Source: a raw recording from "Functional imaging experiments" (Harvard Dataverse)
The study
Two-photon imaging of one mushroom body output neuron type per fly (MBON03, MBON04 or MBON22) in 27 tethered Drosophila, five 5-min trials each: alone, second fly waiting out of sight, just let in, and 1 h and 2 h later. Labels suggest single-housed, group-housed and never-paired flies. The set appears meant to compare activity across social stages and housing.

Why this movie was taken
It is the third trial of one head-fixed adult female on an air-supported ball, inferred single-housed; its alone trial is the control. MBON22 (MBON-calyx) neurites express GCaMP6s and tdTomato. Three panels show one field: top, GCaMP6s (green, calcium); middle, GCaMP6s dF/F (black 0 or less to pale yellow 1 or more; F0 is each pixel's 20th percentile); bottom, tdTomato (magenta, calcium-insensitive). Single plane, 0.386 µm/pixel, orientation unknown; 300 frames 1.00 s apart, each averaging 8 raw frames, aligned and smoothed, edges filled by reflection. No timed stimulus; walking and encounters are not shown. Drift, deformation and bleaching are uncorrected, so changes shared with tdTomato may not be calcium. The authors excluded the first minute because of possible scan-onset effects.

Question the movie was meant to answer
Does MBON22 calcium change over this trial, where and when, and is any change absent from tdTomato?

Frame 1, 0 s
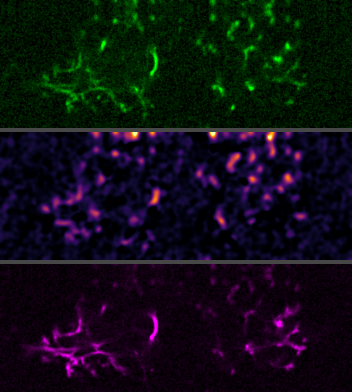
The two branched arbors are neurites of MBON22, a mushroom body output neuron, cut by a single optical plane, so branches that leave the plane appear as isolated puncta. In other work, each hemisphere has one such cell: its dendrites lie in the calyx, the posterior pedunculus and the lateral horn, and its terminals reach the crepine, around the medial lobes, on both sides of the brain (PMC4273437). Projection neurons and Kenyon cell dendrites meet in the calyx, where MBON22 can sample mushroom body activity. The paired arbors could belong to the two hemispheres, and which region they occupy is not stated. When the neuron is depolarised, voltage-gated channels, and possibly transmitter receptors, should admit calcium, which GCaMP6s reports over roughly a second or more, so single spikes are not resolved here. The experiment asks whether this activity changes once a second fly has just been let in.

At the start, GCaMP6s sits moderately above each pixel's low-percentile baseline at scattered spots in both arbors, including the curved neurite between them, rather than evenly along every branch. tdTomato outlines the larger branches strongly, but many of the upper puncta only faintly. That could reflect higher calcium in those puncta, or different expression of the two proteins. A calcium rise is possible, but scan onset, later bleaching or a slightly different tissue position could also raise dF/F, and the brightest spots lie at the reflection-filled edge. This one frame cannot establish a social response.

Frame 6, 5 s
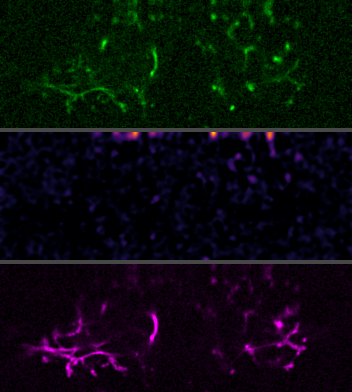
MBON22's raised GCaMP6s signal does not persist: it falls in both arbors and the curved neurite over the first two to three seconds and then stays low in the main branches to 5 s. tdTomato keeps the larger branches strong during the first fall, so some calcium may be leaving the cytosol as channels close and pumps and exchangers clear it. However, this fly's alone trial opens with a similar, smaller dip, so the onset of laser scanning explains the fall at least as well.

The faint dF/F that returns by 4 s is confined mostly to the upper puncta and does not include the main branches, so it is not renewed activity of the whole neuron. Its loss at 5 s is tissue movement: the upper puncta soften, while a long branch of the other arbor sharpens in GCaMP6s and tdTomato also redistributes among fine branches, as if the plane now cuts the neuron at a different depth. The edge spots vanish and reappear abruptly, supporting the earlier doubt that they report activity. This decline cannot be attributed to the second fly.

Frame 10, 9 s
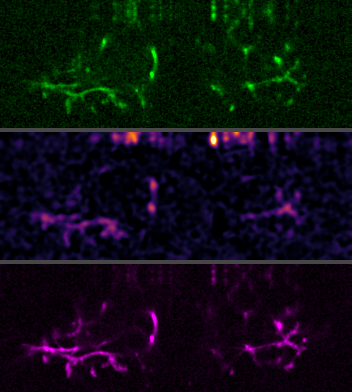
MBON22 probably begins a modest calcium rise across both arbors, which builds over several seconds instead of jumping. dF/F first lifts faintly at 6 s in part of one arbor's long branch. By 7 s it has spread along that branch and into the curved neurite and the other arbor, and it strengthens through 9 s. tdTomato stays strong in these branches without a matching increase from 6 s, making this better evidence for calcium than the earlier fall. A ramp this slow would fit sustained or repeated depolarisation, with calcium entry outpacing clearance and GCaMP6s summing it. Part of it may instead be recovery from the scan-onset dip, because this fly's alone trial shows a smaller recovery over the same seconds. If the arbors belong to separate cells, their near-simultaneous rise would suggest shared input or brain state, though walking and encounters are not shown.

Movement still contributes: the upper puncta fade in both channels, and fine branches change shape. The beaded edge pattern also appears in tdTomato, so it is not activity. The rise still falls within the excluded first minute, so it cannot be tied to the second fly.

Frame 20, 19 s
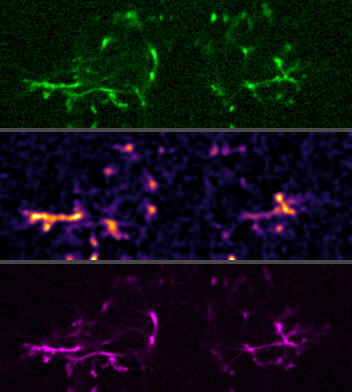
MBON22's calcium rise stalls and then steepens. Both arbors and the curved neurite stay slightly raised to about 11 s, sag at 12–13 s and recover by 15–16 s, as if calcium entry and clearance were briefly near balance. From 17 to 19 s GCaMP6s climbs sharply in both arbors, most strongly along the outer part of one arbor's long branch and at the other's branch point. tdTomato in those branches does not brighten, so renewed excitation that opens calcium channels faster than pumps can clear the ion is the best explanation.

The tissue moves at the same moment: edge filling switches to the opposite border, upper puncta become distinct, and part of the long curved branch fades in both channels and shows little dF/F. That patchiness therefore partly reflects a new optical plane, not local calcium entry, although the fading branch still gains GCaMP6s relative to its tdTomato. The curved neurite hardly joins the last step. A bout of fly movement could produce both motion and activity, but behaviour is not shown, and this remains within the excluded minute.

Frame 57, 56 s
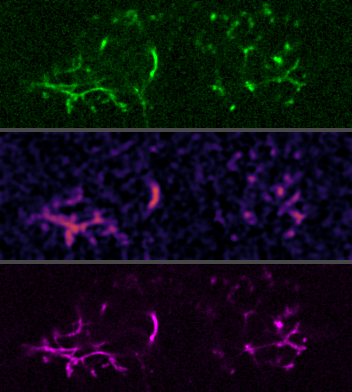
MBON22 moves onto a plateau of high calcium. GCaMP6s keeps climbing in both arbors to about 24 s and then holds, with peaks of similar height near 24, 32 and 42 s and shallow sags between them; a brief tissue shift coincides with the sag at 37–38 s. Because both arbors and the arched branch follow the same course while tdTomato changes little, sustained excitation, with calcium entry kept above clearance, is the best explanation.

Calcium then eases. A step down after 42 s and another by 52–53 s leave the long outer branch at less than half its peak by 56 s, and the other arbor's fork falls with it, so drive is probably waning. The curved neurite declines much less.

Movement adds to the changed pattern at 56 s. The outer branch also dims slightly in tdTomato, the curved neurite's two hot spots merge, a fine side branch emerges above the fork, and the other arbor's upper knob separates from its branch point. Since F0 is set pixel by pixel, which branch looks hottest is weaker evidence for local calcium than the shared rise and fall. All of this remains within the excluded minute.

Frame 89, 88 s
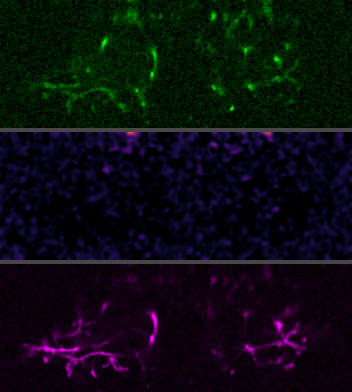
MBON22 surges briefly and then loses its sustained calcium. After a low near 58–60 s, GCaMP6s rises in both arbors within two seconds and peaks at 62–63 s, matching but not exceeding the peaks between 24 and 42 s. It then wanes over about 25 s: weaker by 66–67 s, faint by 72–77 s, briefly up at 85 s and near baseline in the main branches by 87–88 s. tdTomato keeps nearly the same pattern throughout; by 88 s the outer branch is strong in tdTomato yet dim in GCaMP6s. Isolated puncta also hold their GCaMP6s brightness, so neither a lost focal plane nor uniform bleaching explains the fall well.

The decline outlasts GCaMP6s decay, suggesting that excitatory drive wanes gradually, or inhibition grows, while pumps and exchangers clear calcium. The parallel fall across the arbors could come from shared input or brain state, or simply from cells whose terminals reach both sides. The edge spots at 88 s remain suspect. Most of this fall lies beyond the excluded minute, but nothing here links it to the second fly.

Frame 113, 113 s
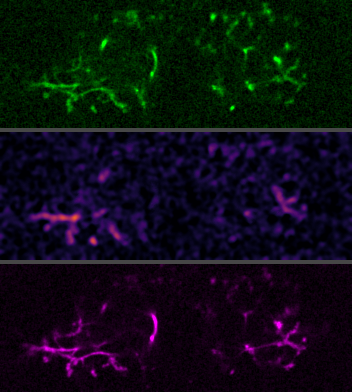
MBON22 stays near its calcium baseline until about 107 s, then shows a well-supported rise. GCaMP6s lifts faintly as soon as the tissue settles at 110–111 s and climbs steeply to 113 s along one arbor's long outer branch, in its side branches and tips, and more weakly at the other arbor's fork. tdTomato returns to nearly the same shape and brightness as at 88 s, so a new plane explains this poorly. Renewed excitation could be opening calcium channels faster than pumps clear the ion.

The brain is displaced at 108–109 s, when tdTomato shows different, parallel neurites and scattered dF/F patches miss the main branches. Those patches are motion, and they hide exactly when the rise began. A bout of fly movement may accompany the activation, but behaviour is not shown.

The curved neurite and the arched branch's middle barely rise, so calcium entry may differ between compartments, or the rise may be too young to show there. No link to the second fly can be drawn.

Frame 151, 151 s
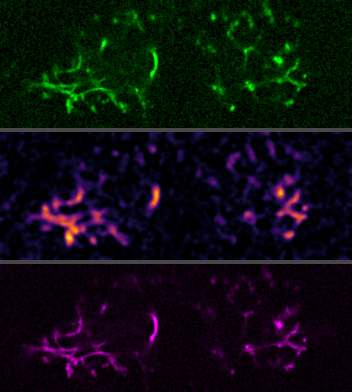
MBON22 stays active throughout this interval, and its calcium waxes and wanes across the whole neuron. GCaMP6s strengthens in both arbors and the curved neurite by 119 s, touches a brief maximum at 125 s, sags without reaching baseline by 131–132 s, then climbs to an equally high, broader maximum at 140–146 s. tdTomato keeps nearly the same shape and brightness through most of that cycle, apart from a one-second shift at 139 s, so calcium is the best explanation. The slow swings far outlast GCaMP6s decay, so excitatory drive, perhaps from Kenyon cells or a behavioural-state signal, is probably fluctuating while clearance continues. The arbors' shared timing fits common input, but bilateral terminals of the same cells would give it too.

The curved neurite and arched branch join the rise by 119 s, so their quiet at 113 s more likely reflected a weaker or earlier phase than the lasting compartment difference I suggested.

At 151 s activity remains high, but dF/F moves from the outer branch to its side branches, and tdTomato rearranges similarly there. That redistribution is mostly a new optical plane. No link to the second fly is shown.

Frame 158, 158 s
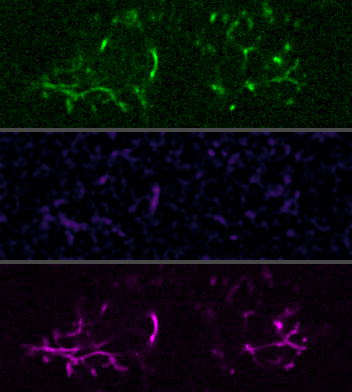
MBON22 loses its raised calcium over about seven seconds, with one steep step. GCaMP6s eases in both arbors through 155 s and holds at 156 s. It then roughly halves along the long outer branch by 157 s and keeps falling, so that by 158 s about a quarter of the 151 s rise remains in the outer branch and the other arbor's fork, and somewhat more in the curved neurite. tdTomato keeps the outer branch, its side branches and the fork bright, while GCaMP6s dims in those same places and many isolated puncta stay bright in it. A real calcium fall therefore explains this better than bleaching or lost focus, although a shift in branch pattern at 157 s exaggerates that step.

The steep step is about as fast as GCaMP6s decay, so excitatory drive probably dropped quickly after a period of weakening, or inhibition cut it off, leaving pumps and exchangers to clear the ion. This is faster than the roughly 25 s waning after 63 s. Both arbors fall together, but neither a behavioural trigger nor the second fly's role is shown.

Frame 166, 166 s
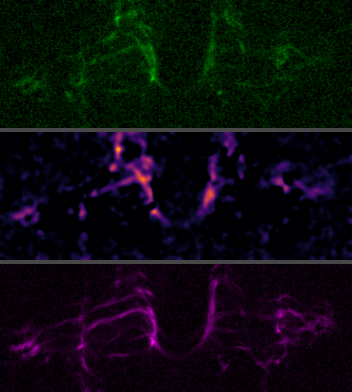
MBON22 finishes its decline, reaching its calcium baseline by about 161 s and staying near it through 165 s, so the fall at 157–158 s was not a momentary dip. GCaMP6s flickers up at 162–164 s in scattered puncta and part of the curved neurite, while the outer branches stay low. That unevenness fits a slight focal shift better than shared excitation, though a small brief rise at 164 s is possible.

At 166 s the brain has probably moved abruptly in depth, because both GCaMP6s and tdTomato exchange the familiar branches for different neurites within about a second. Their high dF/F is not evidence of calcium entry: F0 there came largely from dark background. A strong body movement could displace the brain this way, but behaviour is not shown.

The new plane is anatomically informative. Two thick neurites lie roughly mirror-symmetrically, linked by a faint arc in tdTomato, which supports arbors in two hemispheres with processes probably crossing the midline, as MBON22's bilateral crepine terminals would require (PMC4273437). The curved neurite was probably a slice through one of these. Activity cannot be compared with earlier frames until the original plane returns.

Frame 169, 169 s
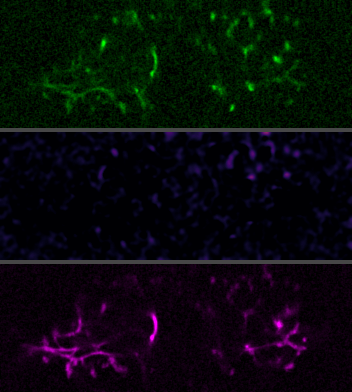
MBON22 is back near its calcium baseline as soon as the brain returns to its earlier depth. By 167 s tdTomato again shows the long outer branch, the curved neurite and the other arbor's fork in their familiar shapes, yet dF/F along them is almost flat. A strong calcium rise at 166 s should have left a GCaMP6s tail over the next second or so. Only a few weak spots remain at 167 s, and most are gone by 168 s, so the high dF/F at 166 s was mainly displacement, though a small brief transient cannot be excluded.

The brain's excursion and recovery within about two seconds suggest a brief body or head movement, perhaps muscle contraction, rather than slow drift. If so, this movement did not bring sustained MBON22 activation, which weakens my earlier idea that movement bouts accompany activity.

By 169 s the upper puncta near the fork sharpen in both channels, so their faint dF/F probably reflects tissue settling, not renewed excitation.

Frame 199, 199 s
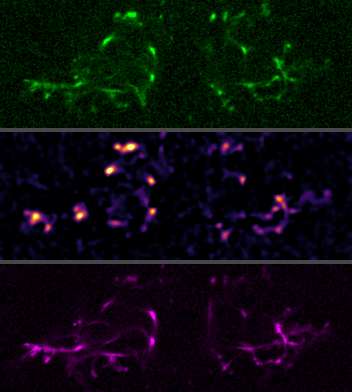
MBON22 stays at its calcium baseline through about 194 s, its longest quiet stretch so far. dF/F is nearly flat in both arbors while tdTomato mostly keeps the outer branch, arched branch and fork sharp, apart from a brief shift at 187 s, so lost focus does not explain the silence. Excitatory drive has probably stayed low, or inhibition has held the neuron down.

At 195–196 s the brain is displaced further than at 166 s, and the new depth shows how the two sides connect. Thick neurites curve in from each arbor and join in a continuous U-shaped arc across the midline, with a second strand beside it at 196 s. This confirms paired hemispheric arbors joined by crossing processes and fits MBON22's bilateral projection (PMC4273437). The dF/F along the arc reflects neurites entering formerly dark pixels, not activity.

By 199 s the tissue is part-way back: the arched branch is still replaced by a straighter neurite and the curved neurite is split into two spots. The hottest dF/F patches mostly mark displaced branches, so their size cannot measure calcium. Even so, GCaMP6s is brighter relative to tdTomato along the outer branch and fork than before the movement, so a real calcium rise probably begins within a few seconds of it.

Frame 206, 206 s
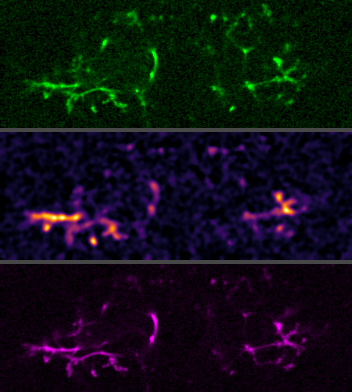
MBON22 does carry a real calcium rise, and it becomes clear as the brain settles back over about five seconds. The arched branch re-forms and the curved neurite rejoins in both channels, while the hot upper patches seen at 199 s fade, confirming that those were displaced neurites. The outer branch and the other arbor's fork instead climb steadily from 199 s. After a slight dip at 204 s, dF/F rises in both arbors to 206 s and extends weakly into the arched branch and curved neurite. tdTomato shows the familiar shapes without matching brightening, although the dF/F background also lifts slightly, so a small part may not be calcium.

Excitatory drive, probably shared by both arbors, must be keeping calcium entry above clearance, because a single brief transient would have decayed by now. Its onset falls between about 194 and 199 s, hidden by the displacement. As at 108 s, and unlike 166 s, this movement is followed by lasting activity, so large movements and MBON22 activation often but not always go together. No link to the second fly is shown.

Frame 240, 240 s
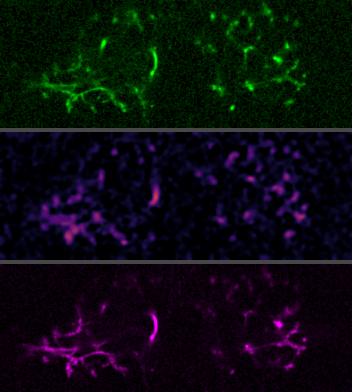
MBON22 holds raised calcium for about another 30 s, so the rise that emerged by 206 s is a sustained active period. GCaMP6s stays above baseline in the outer branch, the arched branch, the curved neurite and the other arbor's fork. It eases to a low near 214–215 s, recovers by 217 s, sags by 231–232 s and peaks again at 234 s in both arbors. The 217 s recovery exceeds the small lift in the dF/F background, and the 234 s surge has a dark background and little matching tdTomato change. Fluctuating excitatory drive, probably shared by the arbors, could sustain repeated calcium entry against clearance.

After 234 s calcium falls again, to less than half of that peak in the outer branch and fork by 240 s, so drive has probably weakened while pumps remove calcium. tdTomato also dims along the outer branch by 240 s while side branches and upper puncta sharpen in both channels, so a new optical plane exaggerates the change and explains much of the scattered dF/F. All the main branches, including the curved neurite, still hold some raised calcium, so the active period has not ended.

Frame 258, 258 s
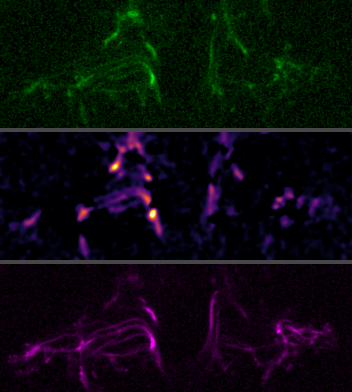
MBON22's active period ends. Calcium keeps easing through 243–244 s and then drops to near baseline in both arbors by 245–247 s, while tdTomato changes little, so excitation probably lapsed and pumps cleared the remaining ion. The curved neurite falls with the arbors, which suggests that its signal at 240 s was real residual calcium.

A small rise follows. GCaMP6s lifts slightly in both arbors from 248 s and is highest near 252–253 s, then is close to baseline again by 254–255 s. dF/F disguises this: its bright spots at 248–250 s mostly mark upper puncta and curved-neurite pixels brought in by a depth shift, whereas the slightly higher signal at 252 s is spread evenly along the main branches and looks dim. Brief, weak excitation could explain it.

By 258 s the brain has moved to another depth, much as at 108, 166 and 195–197 s, and both channels show different neurites. GCaMP6s there is dim despite high dF/F, which fits a dark-background F0, not strong calcium entry. tdTomato reveals strands bending from a thick neurite toward each arbor, again supporting paired hemispheric arbors. Similar parallel strands appeared in the earlier displacements, so they are more likely branches or a second labelled cell than images doubled by movement.

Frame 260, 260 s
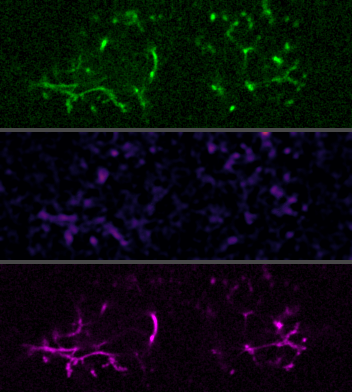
MBON22 is close to its calcium baseline when the brain returns to its usual depth at 259 s. tdTomato again shows the outer and arched branches, curved neurite and opposite fork, but dF/F along them is low. A strong calcium rise at 258 s should have left a GCaMP6s tail one second later, so this supports displacement as the main cause of those hot patches. As at 166 s, the quick recovery suggests a brief body or head movement, perhaps muscle contraction, instead of slow drift.

By 260 s GCaMP6s lifts in the outer branch, the arched branch and the other arbor's fork, and slightly in the curved neurite, while tdTomato stays steady. Weak renewed excitation could be admitting some calcium. Upper puncta sharpen in both channels as the tissue settles, so part of the scattered dF/F is movement, but settling alone does not explain the gain along the main branches. Whether the lift persists matters. The parallel strands have left the plane, so their identity remains unresolved.

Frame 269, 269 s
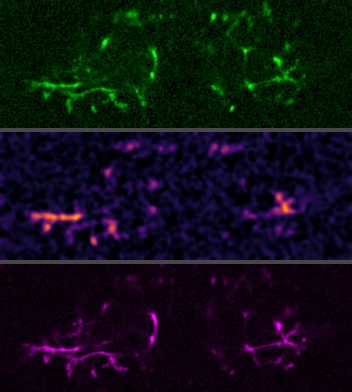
MBON22 enters another active period, so the faint lift at 260 s was probably its start. dF/F stays slightly raised in the outer branch at 261 s, then rises steeply in both arbors by 263 s. It holds through 265–266 s as the curved neurite and side branches join. tdTomato keeps nearly the same shapes through 266 s without matching brightening, so calcium entry is the best explanation. Renewed excitation, probably shared by both arbors, must persist or repeat, because GCaMP6s from a single brief transient would have largely decayed by 269 s.

From 267 s, dF/F weakens in the curved neurite and several side branches while the outer branch and opposite fork stay high. tdTomato's fork narrows to an X-shaped crossing, so a shifted plane probably explains much of this apparent confinement. The extra height at 269 s is uncertain because the dF/F background also lifts. The rise follows the 258 s displacement by several seconds, but behaviour and any role for the second fly remain unseen.

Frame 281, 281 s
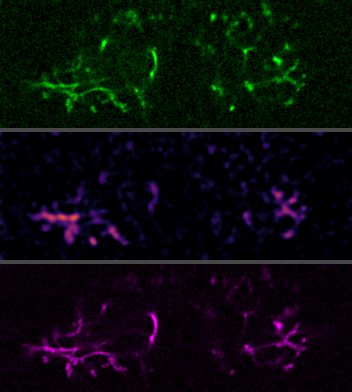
MBON22 stays active for the whole interval, with calcium highest around 272–273 s and then easing slowly in both arbors without reaching baseline. At 271 s dF/F flares in upper puncta and at the two ends of the curved neurite while the opposite fork is still distorted in tdTomato, so displaced tissue adds to that frame. By 272 s tdTomato has regained its usual shapes and GCaMP6s is higher still, with the arched branch, side branches and curved neurite raised again. The peak is therefore real calcium entry, and the confinement at 269 s came mostly from the shifted plane.

From 273 to 281 s, dF/F weakens in the outer branch, fork and curved neurite together while tdTomato changes little. This decline outlasts GCaMP6s decay, so excitatory drive is probably waning rather than stopping abruptly, with some calcium entry still offsetting clearance. The dF/F background darkens at 280–281 s, so the last step may not be calcium, and no link to the second fly is shown.

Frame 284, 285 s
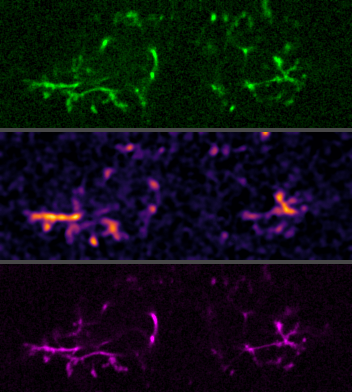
MBON22 probably regains calcium after its slow decline, so the waning drive I described at 281 s was a dip within the active period, not its end. The best evidence comes after 283 s: dF/F climbs stepwise through 285 s along the outer branch, at the end of the arched branch and at the opposite fork, while tdTomato keeps nearly the same shapes without brightening. Renewed excitation, probably shared by both arbors, could again push calcium entry above clearance. The dF/F background lifts over the same two seconds, so the size of the rise is uncertain, although the outer branch gains more than its surroundings.

The change between 281 and 283 s is mostly movement. tdTomato's fork narrows to an X, as at 267–269 s, and dF/F in the curved neurite retreats to its two ends, which then barely change. That patchiness therefore probably reflects a shifted plane rather than local calcium entry.

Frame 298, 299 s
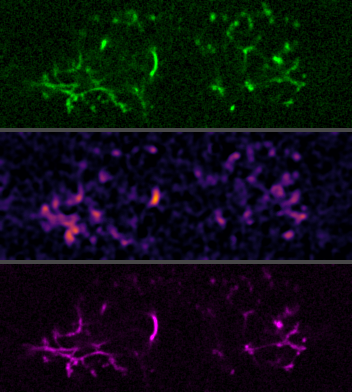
MBON22 keeps fluctuating without becoming quiet. At 287 s the arched branch, side branches and whole curved neurite join the raised outer branch and opposite fork, so the plane is recovering and the calcium rise at 285 s was not confined. By 289–290 s dF/F has dropped by about half in all of them while tdTomato keeps their shapes, so excitatory drive probably weakened and pumps gained on it. It did not stop, because GCaMP6s stays well above the neuron's baseline. Calcium recovers by 291–292 s, dips at 293–294 s, rises in both arbors to 295–297 s and eases again by 298–299 s. These swings of a few seconds fit fluctuating drive close to the speed at which GCaMP6s can follow it.

The patchiness is mostly movement: the curved neurite is nearly flat at 292 s while the outer branch is bright, and by 299 s tdTomato's outer branch dims as side branches sharpen, matching dF/F. The final calcium level is therefore uncertain.

Across the trial, MBON22 alternates between active periods lasting tens of seconds and quiet ones, largely together in both arbors and without matching tdTomato changes. Linking this to the second fly would need behaviour and repeated trials.

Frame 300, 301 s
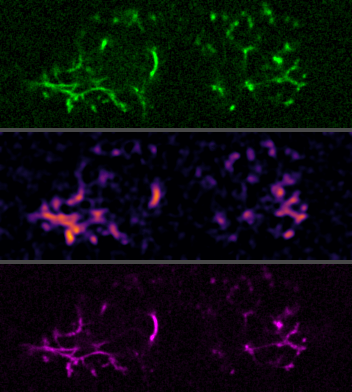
MBON22 probably ends the recording with calcium rising again, so the weak activity at 297–299 s was not simply fading out. From 299 to 301 s, dF/F strengthens stepwise along the outer branch and its side branches, at the opposite fork and branch point, and along more of the curved neurite. tdTomato keeps nearly the same shapes without brightening. The dF/F background darkens by 301 s, the reverse of the background lifts that clouded earlier rises, so a field-wide signal change cannot explain this one. Renewed excitation, probably shared by both arbors, could be admitting calcium faster than pumps clear it.

This partly settles the uncertainty at 299 s: the plane shift explains which branches look active, but not their further increase. The absolute level remains uncertain, and with only two seconds left, the movie cannot show whether this becomes another sustained active period or whether the second fly contributes.

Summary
MBON22 has dendrites in the calyx, posterior pedunculus and lateral horn, one cell per hemisphere, and sends terminals to the crepine on both sides (PMC4273437). Depolarisation should admit calcium, which pumps and exchangers then remove. In this trial the neuron alternated between active periods lasting tens of seconds and quiet ones, in both arbors together. The first minute, which the authors exclude, held a brief dip and then a rise as large as the later ones, with peaks near 24, 32 and 42 s. After a last surge at 62–63 s calcium waned to baseline by 87–88 s. It rose again from about 110 s, peaked at 125 and 140–146 s, and fell between about 150 and 161 s, most steeply at 156–158 s. The neuron then stayed quiet to about 194 s. A rise under way by 199 s lasted, with swings and a peak at 234 s, and ended at 245–247 s. After a weak rise near 252 s, activity returned from about 260 s, peaked at 272 s, eased by half at 290 s without stopping, and was climbing at 301 s. Fluctuating excitation or inhibition probably drives this. Brief brain displacements at 108–109, 166, 195–198 and 258 s brought other neurites into the plane and produced false dF/F.

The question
The movie answers this partly. MBON22 calcium does change, and tdTomato does not share the main changes. The clearest evidence is 169 s against 301 s: tdTomato shows almost the same branches at similar brightness, while dF/F goes from nearly flat to high in the long outer branch, its side branches, the curved neurite and the opposite fork. The fall from 151 to 161 s and the rise from 260 to 266 s agree. Movement prevents precise amplitudes, some onset times and firm claims about single branches.

The same fly's alone trial, and the one with the second fly out of sight, also show slow swings shared by both arbors, so alternation itself does not need a visible partner. The swings are larger here, roughly twofold relative to each trial's own low level, but with one trial per stage, shifting planes and no behaviour or encounter times, this cannot show that the second fly caused any change. The alone trial also opens with a similar dip over the first few seconds, which supports a scan-onset effect for that dip but does not account for the steep rise at 17–24 s.

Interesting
Both arbors rise and fall together. At 195–196 s thick neurites join them in an arc across the midline, so these may be bilateral terminals, and each side may contain branches of the same cells. Synchrony then needs no common input, though shared input or brain state remains possible. I am confident of the synchrony and the crossing, but not of the region imaged. Single-cell labelling with volumetric imaging would separate these.

Three of the four large brain displacements, at 108, 195–198 and 258 s, were followed within about five seconds by an active period; the one at 166 s was not. A movement bout or arousal could drive both, or it may be chance, since the numbers are small. Walking recordings aligned to the imaging would test it.

Several upper puncta stay bright in GCaMP6s but faint in tdTomato, even when the arbors are quiet (88, 169 s). They could be other labelled neurites, autofluorescence, or MBON22 processes with a different expression ratio or resting calcium. The mismatch is clear; its origin is not. Imaging flies lacking GCaMP6s, tracing in a stack and immunostaining both proteins would help.

